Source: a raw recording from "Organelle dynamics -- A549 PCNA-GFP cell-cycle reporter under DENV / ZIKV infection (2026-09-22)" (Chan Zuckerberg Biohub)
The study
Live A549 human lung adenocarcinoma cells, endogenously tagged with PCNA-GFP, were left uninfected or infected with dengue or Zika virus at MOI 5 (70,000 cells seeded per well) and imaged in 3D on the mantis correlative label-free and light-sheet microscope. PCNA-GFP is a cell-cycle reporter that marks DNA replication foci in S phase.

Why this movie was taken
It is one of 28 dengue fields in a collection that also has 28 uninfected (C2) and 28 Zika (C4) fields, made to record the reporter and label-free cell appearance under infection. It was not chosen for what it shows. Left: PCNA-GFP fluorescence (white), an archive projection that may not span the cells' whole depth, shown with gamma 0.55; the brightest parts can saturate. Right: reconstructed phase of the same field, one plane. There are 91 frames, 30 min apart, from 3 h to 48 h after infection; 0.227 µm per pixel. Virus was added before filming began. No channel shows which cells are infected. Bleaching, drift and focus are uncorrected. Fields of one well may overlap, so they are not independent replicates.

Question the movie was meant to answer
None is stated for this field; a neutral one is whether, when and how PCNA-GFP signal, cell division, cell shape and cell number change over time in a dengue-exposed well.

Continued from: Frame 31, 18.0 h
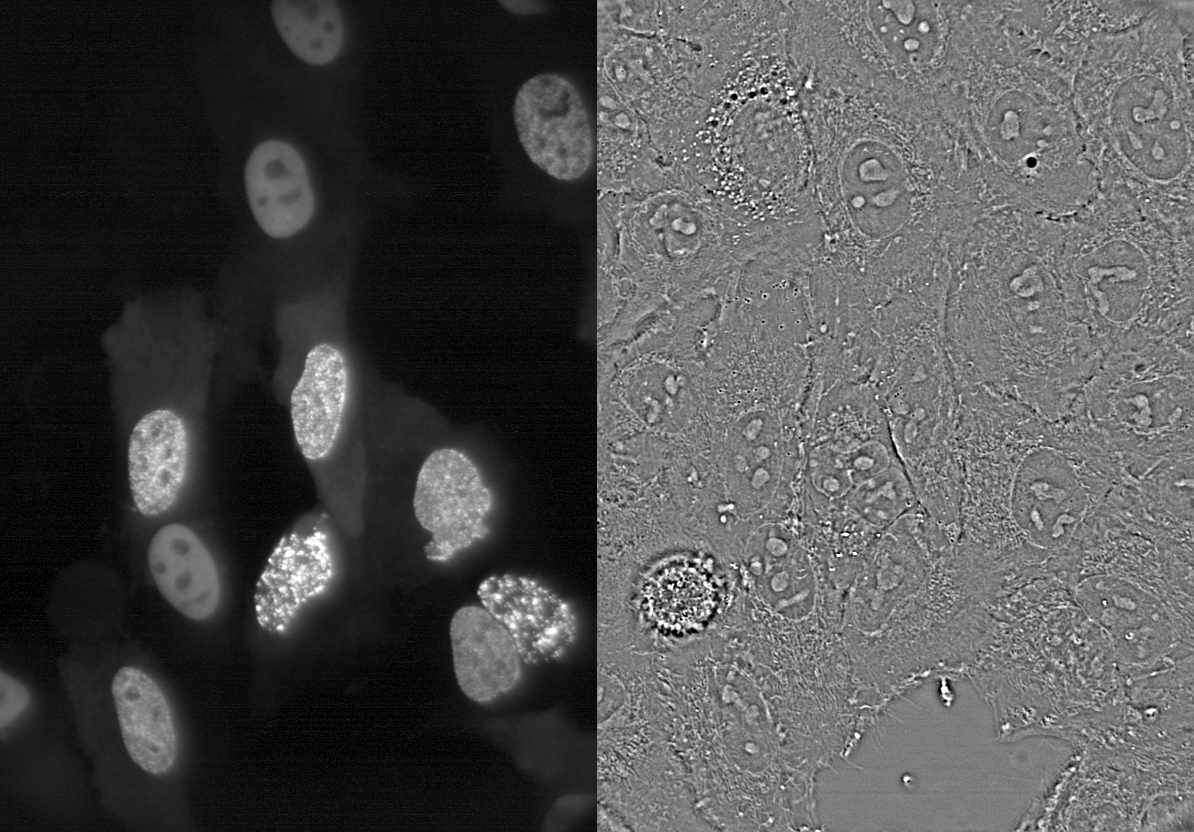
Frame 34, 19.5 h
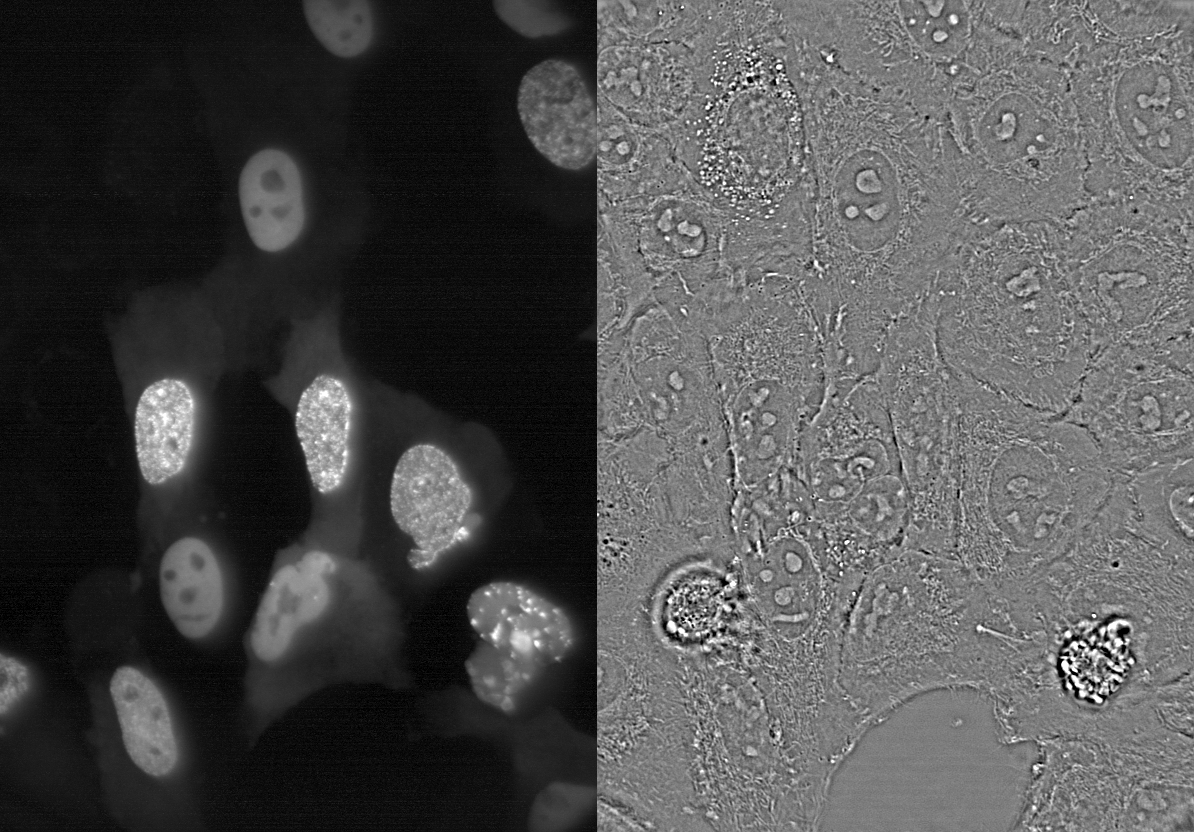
One of the clustered cells is probably dying. The smooth neighbour of the late-S nucleus bubbled into blebs at 18.5 h while its nucleus was still intact, then by 19.0 h shrank to a compact mass with patchy, broken-up PCNA. Blebbing before nuclear loss favours apoptosis over mitosis, although overlap with the late-S nucleus blurs the reading. Dengue can trigger apoptosis, but infection of this cell is unknown.

The first elongated cell lost its many coarse foci between 19.0 and 19.5 h, just as PCNA flooded its cytoplasm. S phase may have ended, after about 12.5 h. But a focus-free bud had bulged from this nucleus, so its envelope may have ruptured there and leaked PCNA; retained nucleolar gaps argue against mitosis.

The lobed nucleus keeps its speckles and bright buds, weakening its G2 call further. A nucleus at the field's edge gained foci by 19.0 h, suggesting S-phase entry. The rounded cell, still blebbing without daughters, looks less like normal mitosis.

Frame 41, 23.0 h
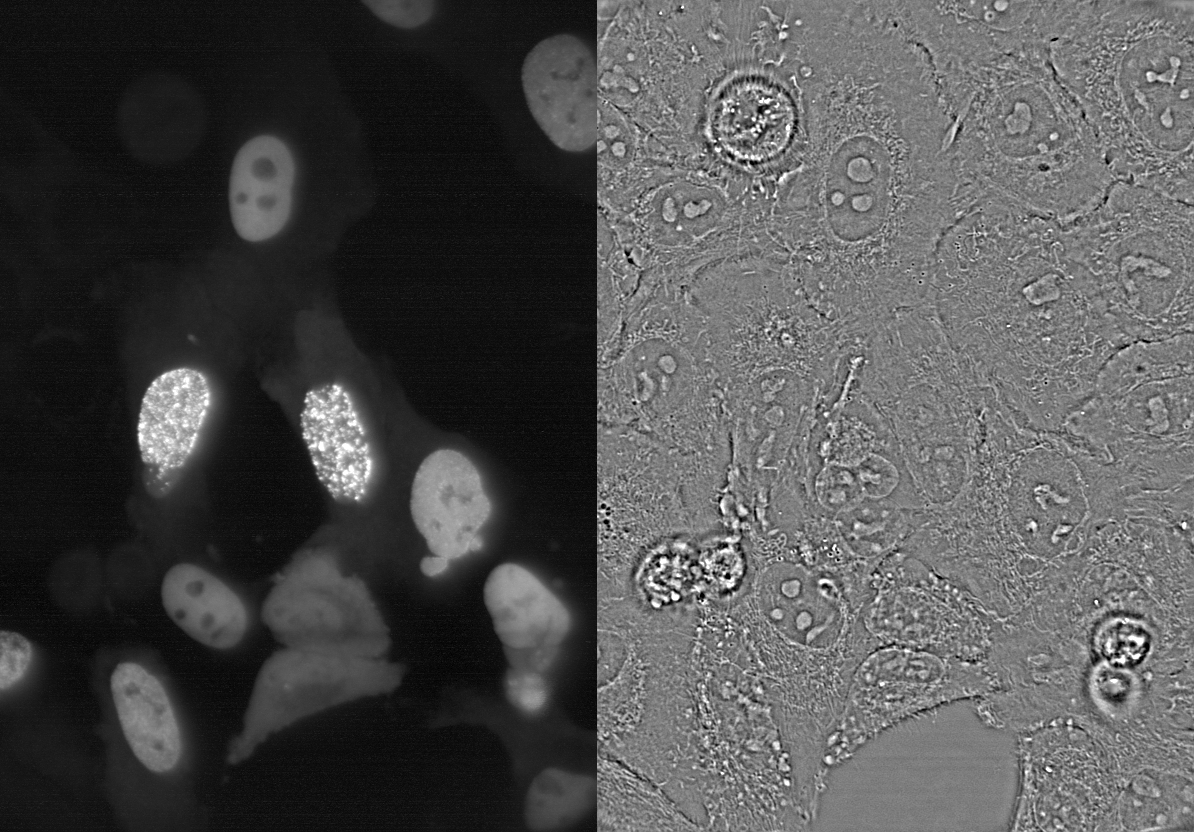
Replication is now giving way to G2 and division. The first elongated cell divided: its budded nucleus stayed intact through 21.0 h, PCNA filled the contracted cell at 21.5 h, two blebbing daughters stood there by 22.0 h, and they had respread by 23.0 h with PCNA still largely cytoplasmic. The bud and the apparent leak therefore did not block mitosis, which followed within about 2.5 h of losing its coarse foci.

The late-S clustered nucleus lost nearly all its coarse foci between 19.5 and 20.0 h, while the lobed nucleus and its buds became smooth by 20.5 h and stayed so, now fitting G2. If its speckles were replication throughout, its S phase lasted about 14 h. Two other elongated nuclei still replicate, one coarsening toward late S. The lowest one faded instead to smooth by about 20.5 h without a coarse-clump stage, so its replication ended, or was abandoned, after about 8.5 h.

The blebbing clustered cell shrank into rounded bodies, supporting apoptosis. The cell round since 17.5 h became two touching, faintly PCNA-positive bodies by 23.0 h, reviving a slow mitosis, though fragmentation is possible. A granule-rich cell rounded abruptly by 23.0 h with faint, diffuse PCNA, probably entering mitosis. No field-wide arrest appears.

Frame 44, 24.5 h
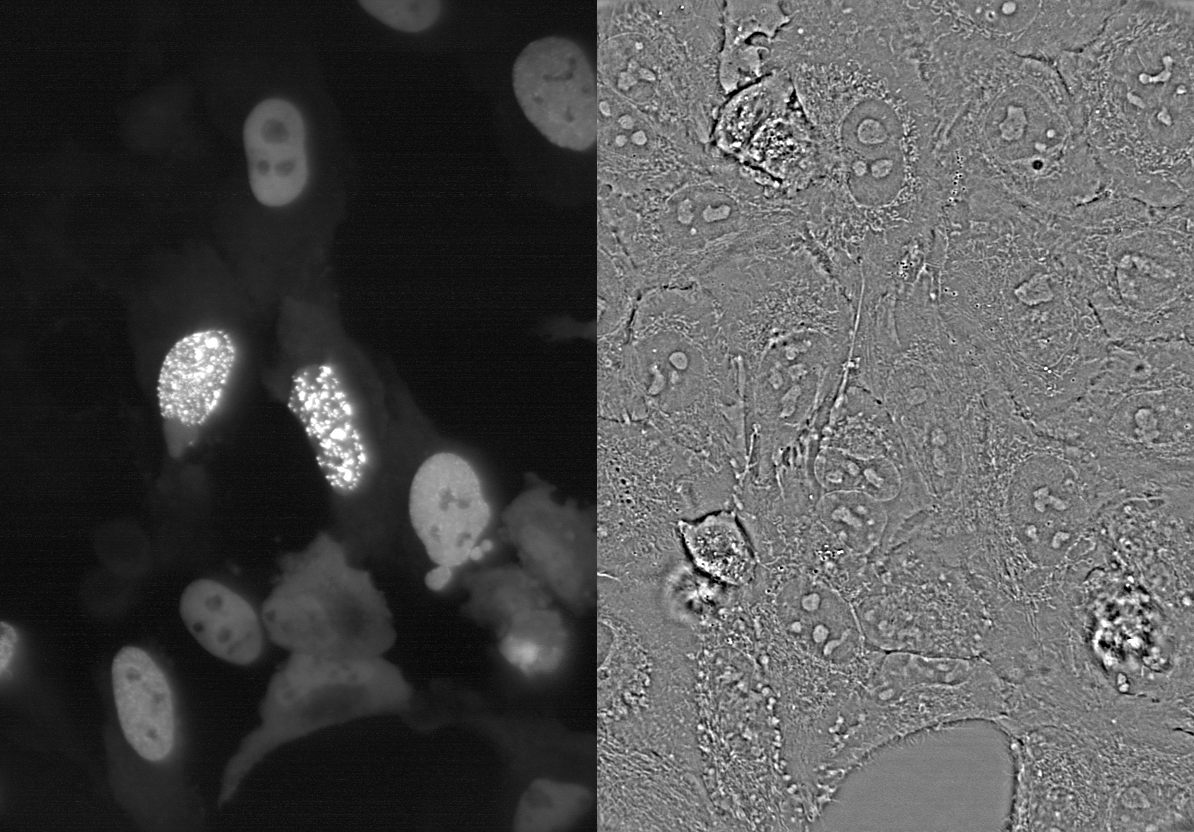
The late-S clustered cell has divided beside its dying neighbour, confirming its G2 call. Its nuclear PCNA began spreading into the cytoplasm by 23.5 h, as expected from envelope breakdown. The cell was blebbing at 24.0 h, and two dim lobes, probably respreading daughters, lay beside the bright apoptotic remnant at 24.5 h. Its G2 lasted about 3 to 3.5 h.

The granule-rich cell blebbed along an elongated axis at 23.5 h and was flattening by 24.5 h, which supports mitosis. One of the two bodies from the long-rounded cell is respreading too, making fragmentation less likely, though two viable daughters are not yet clear.

The right replicating elongated nucleus now has larger PCNA clumps separated by dark gaps, fitting a deeper late-S programme. The left one is coarsening and has formed a focus-free bulge at one pole, probably a chromatin-poor herniation like the earlier bud. The first elongated cell's daughters show faint nuclei but still hold much cytoplasmic PCNA, so re-import is slow. The lobed nucleus remains smooth, consistent with G2.

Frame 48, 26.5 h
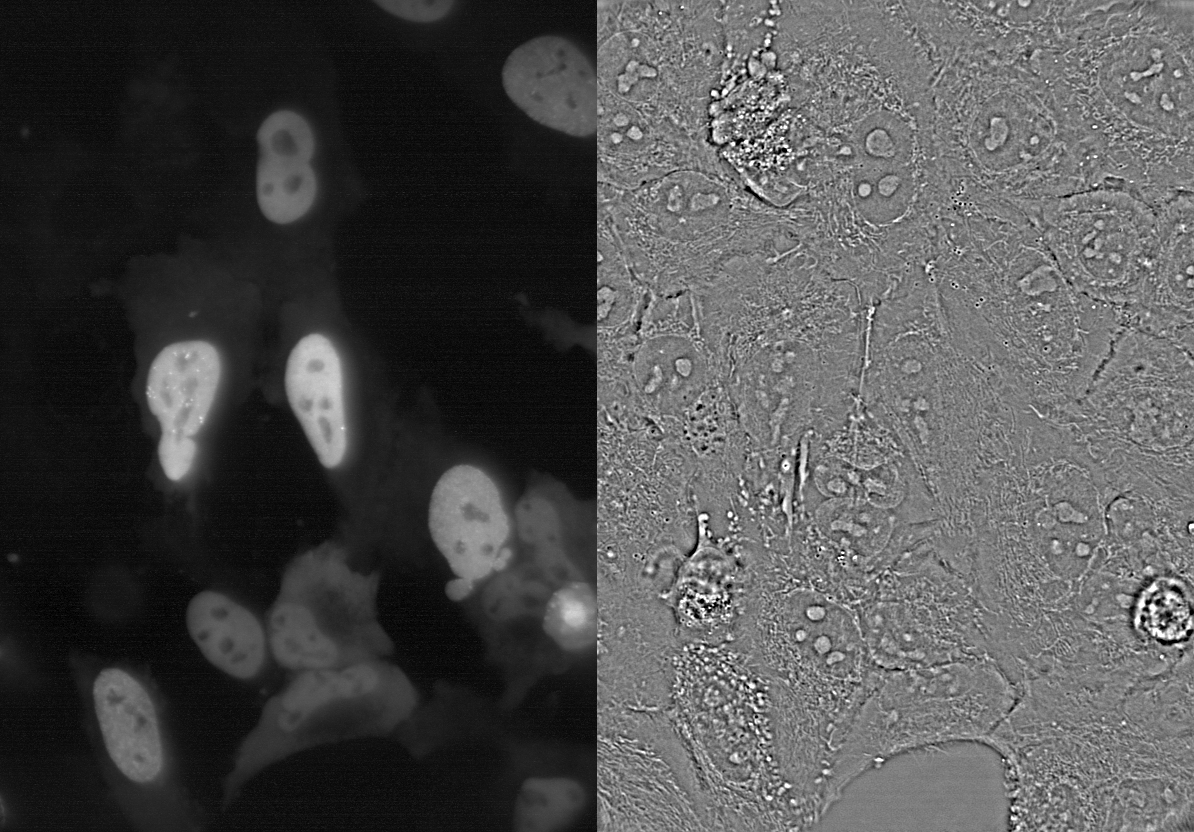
Both replicating elongated cells have now finished S phase. In the right one, PCNA clumps thinned at 25.5 h, shrank by 26.0 h to a few spots beside nucleoli and the nuclear edge, and were nearly gone by 26.5 h, fitting the last heterochromatin being copied. The left one followed by 26.5 h, keeping only small residual spots. If they started between 10 and 13 h, S phase took about 13 to 16 h. As clamps unloaded, freed PCNA filled the left nucleus's focus-free bud, supporting a chromatin-poor herniation that still retains nuclear protein.

The first elongated cell's daughters and those beside the apoptotic cell show clearer nuclei around nucleolar gaps, so PCNA re-import continues slowly. The lobed nucleus has stayed largely smooth for about 6 h, longer than the G2 phases timed so far; perhaps its abnormal chromatin delays mitosis.

Unlabelled cells still divide: one at the field's edge contracted around a spindle-like, striated array at 25.5 h and had respread with a nucleus by 26.5 h. What remains of the long-rounded cell turned granular at 25.0 h, then showed a nucleus-like outline from 25.5 h while staying contracted, so its survival is open. Dengue's contribution remains unresolved.

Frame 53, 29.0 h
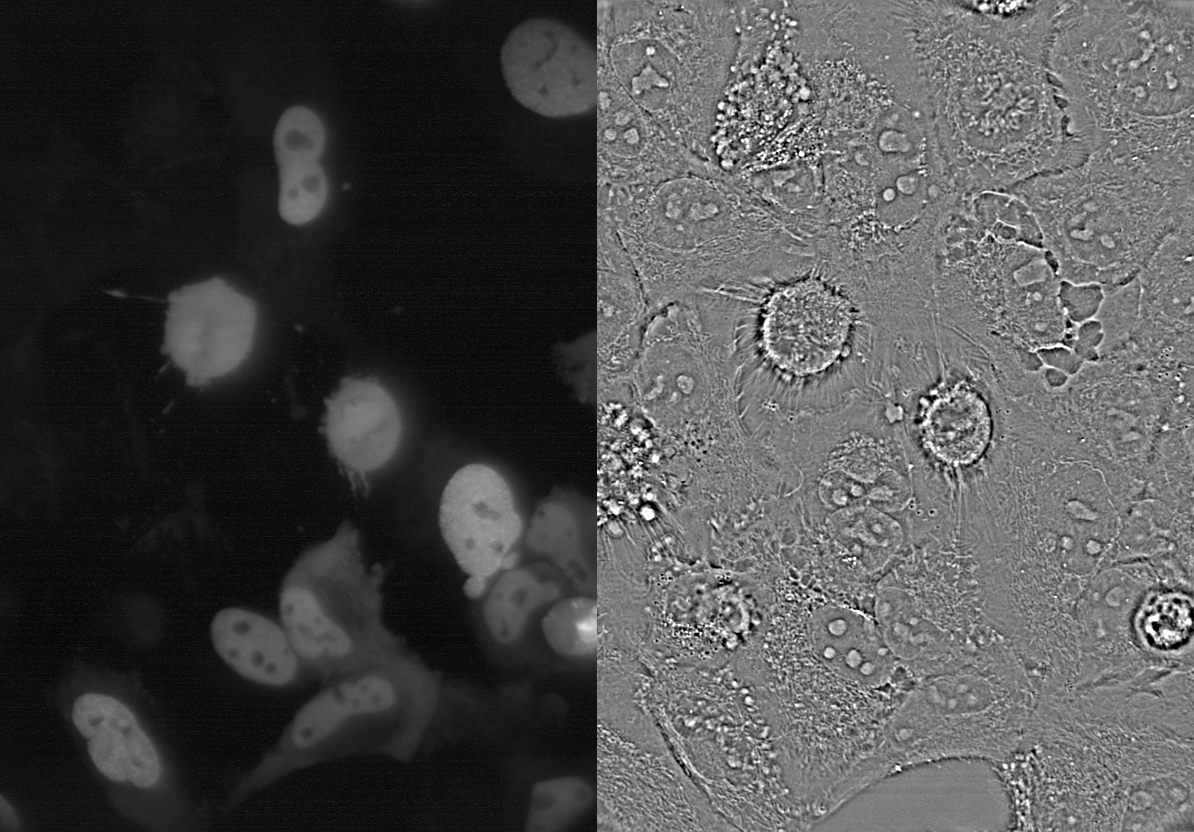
Both elongated cells that finished S phase have now entered mitosis, confirming their G2 state. The right one lost its last PCNA spots by about 27.5 h. Its nuclear PCNA spread through a contracting, spindle-shaped cell by 28.5 h, as expected from envelope breakdown, and the cell was round on retraction fibres at 29.0 h. The left one followed half an hour later, rounding with PCNA throughout. G2 lasted only about 1 to 2 h in each, and neither has visibly divided yet.

In the left cell, PCNA flooded the cytoplasm by 27.0 h while the nucleus dimmed but kept its nucleolar gaps for another 1.5 h; its bud then shrank. Partial envelope rupture, probably at the bud, fits best, repeating the first elongated cell's leak and again not preventing mitotic entry.

A new cytoplasmic change begins: an open mesh of vacuole-like spaces surrounds the upper bilobed nucleus at 27.0 h, and a similar honeycomb appears in an unlabelled neighbour by 28.5 h. ER swelling or local retraction could produce it; a viral cause is a guess. The long-rounded cell's remnant, meanwhile, is respreading at 29.0 h. The lobed nucleus remains intact, about 8.5 h after becoming smooth, so a delay or arrest in G2 is more plausible.

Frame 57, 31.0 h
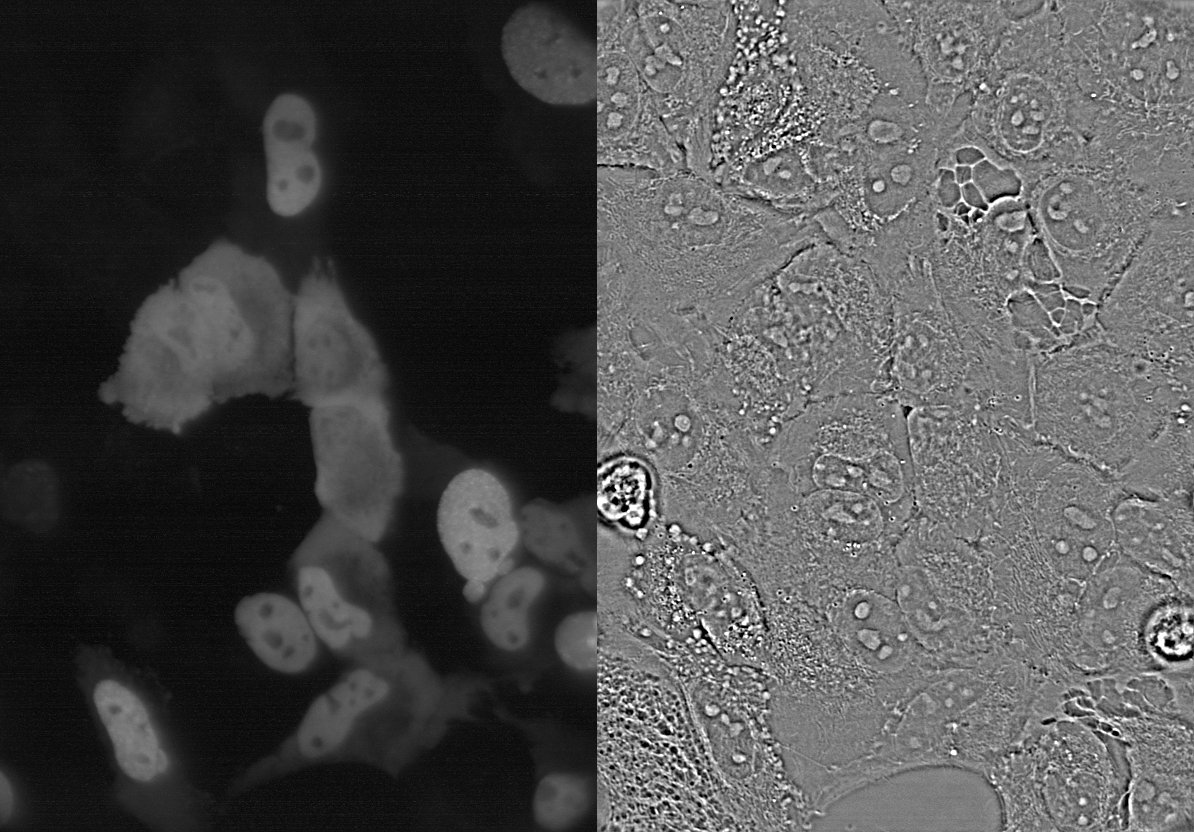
Both reporter-positive mitotic cells have completed division, so their spindles and cytokinesis worked despite one cell's earlier nuclear leak. Each became two blebbing daughters by 29.5 h, about 1 h or less after PCNA spread through the cell. The blebs had mostly subsided and the daughters respread by 30.0 h, probably as cortical tension relaxed and adhesion returned. An unlabelled cell near the upper edge also appeared as two contracted bodies at 29.5 h, and a round nucleus with nucleoli stood there by 30.0 h.

Nuclear recovery is slower. By 31.0 h the re-formed nuclei, marked by nucleolar gaps, are hardly brighter than the cytoplasm; beside them lie dim, granular zones of cytoplasm that exclude PCNA, probably crowded with organelles. Import rebuilds over hours, as in the earlier elongated-cell daughters, whose nuclei now stand out more clearly.

The lobed nucleus remains smooth to finely mottled with intact buds, about 10.5 h on, strengthening a G2 delay. At the edge, a blebbing cell that was in view by 29.0 h condensed into a compact mass by 31.0 h, probably dying. The long-rounded cell beside it instead spread out and shows nucleoli, favouring recovery. Honeycomb vacuoles persist in the unlabelled cell and begin to fill another at the lower edge by 30.5 h; dengue's role is unknown.

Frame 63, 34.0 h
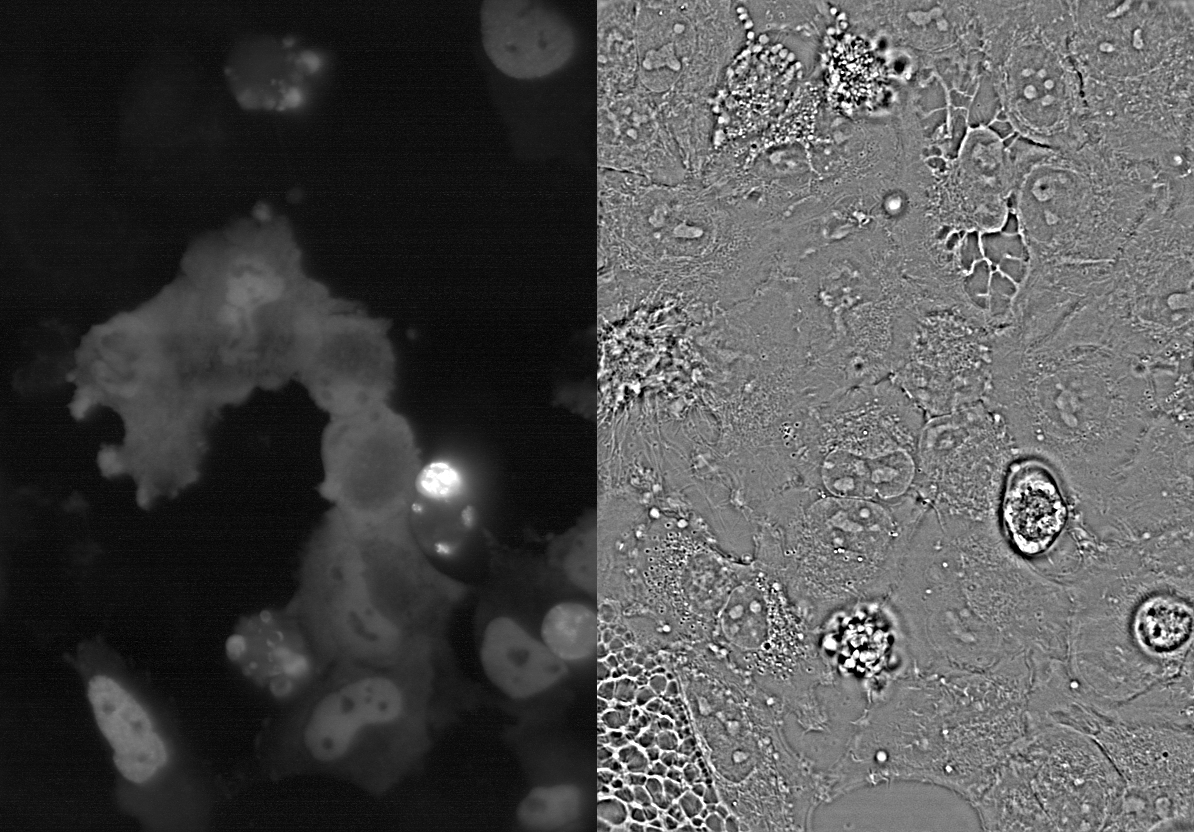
Death now dominates: three reporter-positive cells have collapsed within about 1.5 h. The lobed cell ended its long G2-like delay without dividing. At 31.5 h its nucleus became coarsely mottled as its cytoplasm turned granular; by 32.0 h the cell had contracted on retraction fibres, its nucleus a small, intensely PCNA-bright ball and its buds separate fragments. PCNA staying in condensing pieces, rather than spreading through the cell, fits apoptotic pyknosis and nuclear fragmentation, not mitosis. Unrepaired damage or an abnormal genome could have triggered it.

The other two are sisters, born when the reporter-bright cell divided at 7.0 h: the upper bilobed nucleus and the smooth one that slid past the leftmost elongated cell. Both looked intact at 32.5 h and both broke into patches by 33.0 h as their cells shrank and blebbed. Neither had formed replication foci in 26 h, so they probably died from a prolonged G1 or quiescence; shared inheritance or coincidence could explain the timing. Dengue can kill at this stage, but without an infection marker the cause stays open.

An unlabelled cell contracted into a granular mass by 34.0 h, and vacuoles now pack the lower-edge cell. The newest daughters stay spread; one pair has crescent nuclei with nucleolar gaps, displaced by dim, PCNA-excluding cytoplasm.

